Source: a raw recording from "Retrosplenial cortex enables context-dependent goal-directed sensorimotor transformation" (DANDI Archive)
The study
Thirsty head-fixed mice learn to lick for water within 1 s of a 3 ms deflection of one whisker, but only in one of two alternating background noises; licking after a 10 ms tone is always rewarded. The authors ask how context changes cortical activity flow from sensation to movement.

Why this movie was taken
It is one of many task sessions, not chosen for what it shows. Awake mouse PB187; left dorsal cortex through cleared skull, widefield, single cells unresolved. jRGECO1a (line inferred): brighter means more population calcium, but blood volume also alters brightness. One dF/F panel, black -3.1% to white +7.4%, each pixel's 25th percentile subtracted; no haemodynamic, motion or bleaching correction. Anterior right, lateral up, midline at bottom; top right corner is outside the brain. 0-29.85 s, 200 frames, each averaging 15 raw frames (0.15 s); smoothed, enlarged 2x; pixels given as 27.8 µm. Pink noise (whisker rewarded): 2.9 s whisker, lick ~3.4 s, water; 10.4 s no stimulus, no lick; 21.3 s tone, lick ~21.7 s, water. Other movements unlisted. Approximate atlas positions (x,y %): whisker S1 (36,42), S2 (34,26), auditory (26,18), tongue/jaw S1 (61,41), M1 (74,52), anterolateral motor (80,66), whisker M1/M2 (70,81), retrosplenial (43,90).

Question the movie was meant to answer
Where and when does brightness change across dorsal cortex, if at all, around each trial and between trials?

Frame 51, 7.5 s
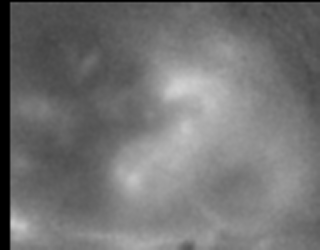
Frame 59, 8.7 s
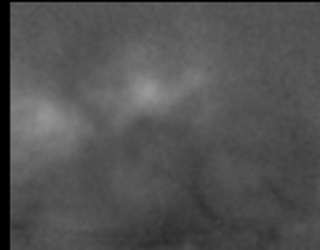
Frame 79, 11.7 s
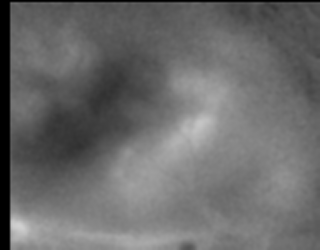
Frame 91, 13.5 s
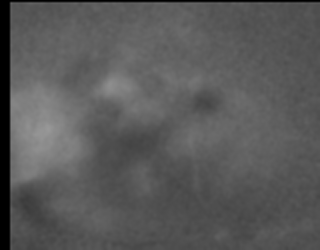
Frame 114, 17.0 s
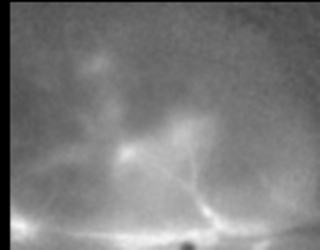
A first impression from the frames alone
Whisker motor cortex and the lick-like frontal arc appear to be mutually exclusive. Seen: in the movement-like states (7.5, 11.8, 22.5 s; less clearly 3.3 s) the frontal arc bends around a low patch near whisker M1/M2. At 19.5, 20.0, 21.0 and 21.3 s nearly the same place is a bright focus paired with the whisker S1 bursts, and at 20.0 and 21.3 s an oblique band of lateral motor cortex beside the burst is dark. The notes treat these states separately. Inference: the two networks may be competing whisking and licking programmes, with each active state leaving the other's motor territory silent or suppressed. Alternatives: whisker motor cortex is simply not recruited in lick-like states, or the few events align by chance.

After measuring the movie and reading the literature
Whisker and licking motor areas rise together
In six short imaging clips, the whisker motor patch and the licking areas around it brightened and dimmed mostly together; during licking the patch rose less, but it was not switched off.

Mutual exclusion fails the part of the proposed test that can be run; the filmed-behaviour and blood-corrected parts cannot be run here. The picture the first reader described is nevertheless partly there. During licking-like states a bright band covers tongue and jaw cortex and curves round the front, and the whisker motor patch inside it is dimmer, below all its surroundings in 59 of 200 frames. At other moments the same neighbourhood lights with whisker sensory cortex, most focally at the delivered whisker deflection.

Dimmer is not silent. In 13 of 13 lick or lick-like windows from four movies, three with a laser on, the patch's mean rises. In this clip patch and band share 32 of 50 top-quartile frames, against 12.5 by chance, and correlate at +0.79. Across five calcium movies, large steps in patch and lateral band agree 191 times and oppose 16 times. The dark lateral band does not belong to whisker bursts: lateral cortex is below its median in 27 of 57 bursts, and none of its ten darkest frames in this clip falls in one.

Several results go the other way. Between 3.15 and 3.45 s the patch falls from 3.0 to 0.8% while lateral cortex rises; a similar crossing follows 21.45 s. These fit a handover from whisker response to licking, but brief inhibition is possible. In PB176, a non-licking clip, the relation becomes weakly negative after global regression (-0.21). Positive raw coupling also appears in the calcium-insensitive movie (+0.85), so part of it may be blood, light or movement. An index contrasting whisker and tongue territories was rejected because that control reproduced it (0.68 against 0.65).

Processing could matter. Averaging 15 raw frames can merge alternation faster than 0.15 s into apparent joint activity. Subtracting each pixel's 25th percentile moves the zero, so dark does not mean inhibited, but it cannot change correlations. This is 30 s from a session of over 5,000 s, selected without regard to this question. The local hole is absent from tdTomato, which favours calcium, though that mouse did not lick.

The likeliest account is unequal recruitment on a shared rise; its cause is untested, and it applies to the clips counted, from two licking mice. PMC8285666, the nearest paper opened, reports a whisker-evoked orofacial dip followed by joint rise of whisker and tongue motor areas. PMC6859494 maps separate whisker and tongue-jaw motor centres. The source paper makes whisker motor cortex an intermediary between whisker and tongue-jaw areas. Little remains that is new.

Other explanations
(a) Competing whisking and licking programmes that silence each other (about 5%). For: the two opposite-going sequences above; PB176's weak negative residual. Against: 32 of 50 joint top-quartile frames, hole rising in 13 of 13 windows, 0 of 10 darkest lateral-arc frames with an S1 burst in each of five calcium movies. Focus minus lateral arc follows S1 minus tongue/jaw S1 (r = 0.65) but equally in tdTomato (0.68), so this is no support. (b) A brief orofacial dip after whisker input, as in PMC8285666, as an added contribution (about 25%; may coexist with the main explanation). For: lateral arc 2.7 to -0.2% in frames 19-21 at the deflection; in PB176 tongue/jaw S1 falls 1.8 to -0.5% in frames 91-93 with the 13.7 s deflection. Against: lateral arc below median in only 27 of 57 S1 bursts; 0.15 s frames are too slow to time it. (c) Blood, vessel or bone lowering gain (about 15%). For: a brightening vein borders the hole, no haemodynamic correction, hole weak in PB189. Against: the same site is a focal bright spot in frames 20-21; no local hole in tdTomato. (d) Sequential handover, whisker response decaying as lick activity grows: fits frames 19-24 and 141-146 and needs no inhibition; compatible with the main explanation. (e) Chance alignment of the hole with licks: unlikely, as it recurs in three movies of this mouse.

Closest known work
Nearest: PMC8285666 (Esmaeili 2021; opened, passages). Widefield, same laboratory: whisker deflection excites wS1/wS2, tjS1/tjM1 briefly decrease (also in tjM1 firing), then wM1, wM2, tjM1 and ALM rise. Same: whisker response with orofacial dip, then whisker and lick motor areas both rising. Differs: trial averages in a delayed-lick task. Left as new: only a single-clip description of unequal gain at lick time, without behaviour video. PMC6859494 (Mayrhofer 2019; opened, passages): separate wM1 and tjM1 centres by stimulation and widefield; wM1 inactivation did not change hit rate. PMC5196025 (Sreenivasan 2016; opened, passages): wM1 drives whisking and depends on wS1; the same region may serve licking. PMC13313688 (source; opened): wM1/2 as intermediary. PMC13346651 (opened for terms): no relevant suppression passage found. PMC7901152: search listing only, not opened.

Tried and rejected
Free vessel registration: unphysical (95th percentile 57 and 86 px; first script failed). Bounded registration: within 1 px in all usable frames of main (23), but unusable in 27 of 50 and implausible in PB189. Focus minus lateral arc against S1 minus tongue/jaw S1: r = 0.65, rejected because tdTomato gives 0.68. Global regression alone: rejected because it biases correlations downward; distance-matched pairs used. Hole below two arc regions: rejected because a smooth tdTomato gradient passes (19 of 20 frames); replaced by the five-sector ring. Lagged correlation gave no negative lag in main (0.19-0.70); in PB176 it is slightly negative at long lags (to -0.19).

